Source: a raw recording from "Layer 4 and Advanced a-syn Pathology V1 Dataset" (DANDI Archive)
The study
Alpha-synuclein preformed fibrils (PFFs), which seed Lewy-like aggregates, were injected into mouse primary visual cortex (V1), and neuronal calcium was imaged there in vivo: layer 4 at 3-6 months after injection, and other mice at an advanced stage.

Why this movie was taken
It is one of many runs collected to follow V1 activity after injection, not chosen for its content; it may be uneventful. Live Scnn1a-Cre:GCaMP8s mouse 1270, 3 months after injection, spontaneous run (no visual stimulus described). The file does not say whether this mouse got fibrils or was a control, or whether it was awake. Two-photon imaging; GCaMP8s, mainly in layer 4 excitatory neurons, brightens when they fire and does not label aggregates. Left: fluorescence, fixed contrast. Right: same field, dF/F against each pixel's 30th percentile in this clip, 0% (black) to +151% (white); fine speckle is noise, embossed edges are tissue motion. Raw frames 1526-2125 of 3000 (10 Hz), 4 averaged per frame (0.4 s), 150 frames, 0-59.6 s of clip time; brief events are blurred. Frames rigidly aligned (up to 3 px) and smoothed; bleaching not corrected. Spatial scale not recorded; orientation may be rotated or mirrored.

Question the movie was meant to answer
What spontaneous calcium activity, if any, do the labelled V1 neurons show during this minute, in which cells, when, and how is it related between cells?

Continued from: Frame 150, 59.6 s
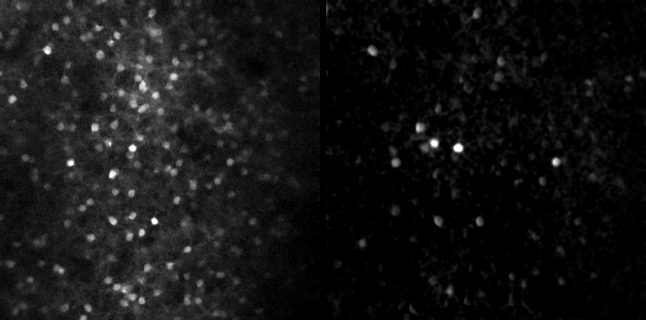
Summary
These V1 excitatory neurons, mainly in layer 4, are driven by thalamic and recurrent cortical synapses. Spiking admits calcium, which GCaMP8s reports. Over the minute, a small, changing subset of neurons fired while most labelled somata stayed near baseline. Lower-field neurons dominated at first, and one beside them burst at 7.6 s and again at 24.4 s, each time with the same two-sided process. About a dozen scattered somata rose together at 14.0-14.4 s with a diffuse signal, then decayed. The mid-field neuron fired strongly from 15.2 s, overlapping with its up-right neighbour, but the two declined separately. Movement around 31-34 s left a lasting focal shift: many weakly raised cells dropped together and others came into view, so the change of active set there is only partly firing. A soma left of mid-field gave a brief transient at 31.6-32.4 s and fired again from 58.4 s. The up-right neighbour became strong again at 35.2-36.4 s. The near-centre neuron was raised from about 33.6 s; it saturated by 48.0 s, dropped by 53.2 s, recovered by 55.2 s and stayed high to the end. Multi-second signals probably reflect repeated spiking, while isolated declines fit reduced firing and calcium clearance.

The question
The movie answers this partly. Spontaneous activity is clear: scattered neurons showed short transients (7.6-10.4 s; 31.6-34.0 s) or runs lasting several seconds (mid-field neuron from 15.2 s; near-centre neuron from about 33.6 s). The frames at 0.0, 16.4, 36.4, 48.8 and 59.6 s show different active sets, with some repeat participants. Relations between cells are less clear. Onsets were usually staggered, and cells that rose together often separated later. At 14.0-14.4 s, 12 of 118 tracked somata rose together, more than shuffled timing gave, while the tissue was fairly steady; this is the best candidate for shared drive, yet most somata stayed dim. Similar numbers rose at 48.8 and 52.0-52.8 s, with more movement. Movement, the focal shift, 0.4 s averaging and display saturation prevent firm claims about coupling or spike counts. Unknown treatment rules out conclusions about synuclein.

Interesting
1. A few neurons held activity for many seconds, and some returned after long quiet periods, such as the mid-field neuron's up-right neighbour and the soma left of mid-field (31.6 and 58.4 s). Persistent input or high intrinsic excitability could explain this; disease-related hyperactivity is only a guess. I am confident of the long signals, not their cause. Test with cell-attached recording, longer imaging and matched PFF and control mice.

2. Thin processes dimmed before nearby active somata (8.8, 16.4 and 25.6 s). In the neuron that burst twice, the same process rose and faded with both bursts, falling close to background while the soma kept roughly 70-80% of its peak. This could mean faster calcium clearance in dendrites. My confidence is moderate, because focus is uncertain. Test with fast volumetric imaging of sparsely labelled cells.

3. Diffuse signal rose repeatedly by roughly 7-12%, sometimes with clear movement (0.8, 49.6 and 55.6 s) and sometimes with little (14.4, 15.6-16.0 and 36.8 s). Arousal or body movement could recruit neuropil, or tissue motion could create part of the signal; in behaving mice, axial motion alone can produce calcium-like changes [PMC7318612]. My confidence in a neuronal cause is moderate for the steady-tissue episodes and low for the others. Test with a calcium-insensitive structural marker, axial motion tracking, and pupil and locomotion recording.

